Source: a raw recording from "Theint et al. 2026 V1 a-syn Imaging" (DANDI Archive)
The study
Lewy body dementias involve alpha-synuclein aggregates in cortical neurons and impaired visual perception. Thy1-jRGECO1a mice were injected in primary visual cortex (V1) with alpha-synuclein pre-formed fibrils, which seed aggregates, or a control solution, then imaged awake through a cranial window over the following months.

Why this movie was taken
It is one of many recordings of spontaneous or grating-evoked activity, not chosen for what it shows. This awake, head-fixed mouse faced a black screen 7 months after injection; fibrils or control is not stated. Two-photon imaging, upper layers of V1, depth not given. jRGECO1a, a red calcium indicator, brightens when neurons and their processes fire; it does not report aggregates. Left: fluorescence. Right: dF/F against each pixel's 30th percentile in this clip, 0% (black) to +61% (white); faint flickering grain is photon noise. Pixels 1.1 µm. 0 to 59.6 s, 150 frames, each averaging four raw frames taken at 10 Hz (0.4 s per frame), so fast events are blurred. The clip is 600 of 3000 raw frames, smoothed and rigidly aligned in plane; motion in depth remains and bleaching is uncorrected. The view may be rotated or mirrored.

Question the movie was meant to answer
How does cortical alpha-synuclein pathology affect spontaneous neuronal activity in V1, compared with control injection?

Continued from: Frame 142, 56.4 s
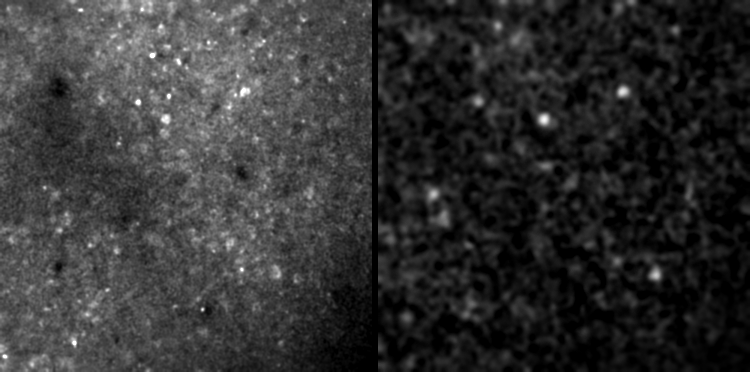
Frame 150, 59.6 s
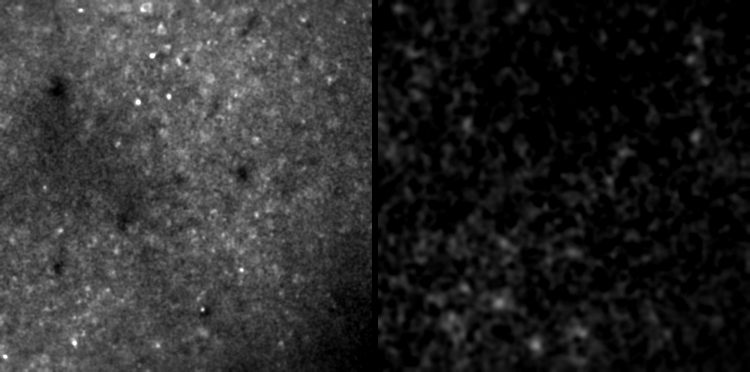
The network carries its co-activation through one more change of members, then ends the clip near baseline. The strongest neuron of 56.4 s climbs to the dF/F ceiling by 56.8 s with its soma brighter in fluorescence, so it kept spiking, while several partners fade and diffuse signal rises in the upper field. By 57.6 s it is nearly gone and about 30 somata are raised, two near opposite edges at the ceiling, one with a streak that is probably a dendrite. Diffuse signal is now strongest low in the field, so the neuropil rise has moved across the tissue within about a second.

Both edge cells keep about a third of their signal at 58.0 s, an ordinary loss for this indicator, and by 58.4 s most tissue is at or below baseline. Puncta dim by about 10% at 58.0 s, near noise, so a slight depth shift may contribute. One weaker cell from 56.4 s reappears at 58.0 to 58.4 s, suggesting renewed spiking. At 59.6 s only weak signal returns, mostly low in the field.

The clip shows sparse activity with shifting membership, gathered into group events and brief lulls; without treatment or a comparison animal, it cannot show an effect of alpha-synuclein.

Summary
Excitatory neurons in awake V1 stay active at a black screen through recurrent, thalamic and arousal-related input. Their spikes admit calcium, which brightens jRGECO1a until it is cleared; here strong somata kept a median of 44% of their peak signal after 0.4 s. The network showed sparse firing with rapidly changing membership. It began nearly quiet at 0.0 s, with one ring-shaped soma standing out. Scattered groups then brightened together, the largest (about 20 to 30 somata) at 10.0, 12.8, 22.0 to 22.4, 27.6 to 28.4, 48.4 and 56.4 to 57.6 s, usually dissolving within a second or two. These groups are larger than independently firing cells would give: the count of active somata varied far more than after shifting each cell's record at random. Lulls lay between them, some lasting one 0.4 s frame (15.6, 25.2, 53.6 s). Some neurons burst again and again; one reached or neared the dF/F ceiling around 3.2, 6.0, 20.4 to 21.6, 31.6 and 56.0 s. Streaks beside several somata were probably dendrites.

Field fluorescence swung by up to 10% between frames and tracked the number of active somata (correlation about 0.76). Small inert puncta did not follow it, so most of the swing is probably neuropil calcium, which in V1 is coherent over at least 200 µm (PMC5519560), rather than laser power, bleaching or focus. Slight depth shifts remain possible at 27.6 to 28.4 and 58.0 s. At 59.6 s only weak signal remained, mainly low in the field.

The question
This movie does not answer the question. It shows that neurons in this mouse fire spontaneously 7 months after injection: somata brighten locally while most neighbours stay dim (5.2, 13.6, 31.6, 41.6 s), in scattered groups (10.0, 22.4, 57.6 s) separated by lulls (15.6, 34.4, 53.6 s). Whether such activity is normal, raised or reduced cannot be judged, because treatment is unstated, there is no comparison animal and jRGECO1a does not reveal aggregates. A one-minute clip without pupil or running data also limits rate and synchrony estimates. In somatosensory cortex, striatal fibril seeding raised spontaneous activity nine months later, and raised correlations during whisking but not at rest (PMC8643497), so behaviour must be tracked. An answer needs event rates and correlations from many fibril- and control-injected mice, with pathology mapped in the same cortex.

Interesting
1. Groups are scattered rather than local. Pairs of neighbours sometimes fired in succession (8.4 to 8.8 s, 32.0 s), but across all active cells, pairs 20 to 30 µm apart were no more correlated than distant ones once the shared rise was removed. Input common to the whole field may matter more than local wiring here. Confidence is moderate for this clip. Longer recordings with shuffled controls, then paired patch recording, would test this.

2. Diffuse signal and somatic bursts can separate: bursts persisted as diffuse signal fell at 13.6 and 41.6 s, and one neuron reached the ceiling almost alone at 43.6 and 49.6 s. Local firing may not need field-wide drive. Confidence is moderate. Fast volumetric imaging with pupil and locomotion tracking would separate focus, arousal and input.

3. Several compact bright puncta persist from 0.0 to 59.6 s with little dF/F. They are most likely jRGECO1a stored in lysosomes, which happens in healthy Thy1-jRGECO1a mice too (PMC6181368), so they need not signal pathology; lipofuscin is possible. Persistence is certain, identity is not. Spectral imaging, then post-mortem lysosomal and phospho-synuclein staining of the same field, could identify them.

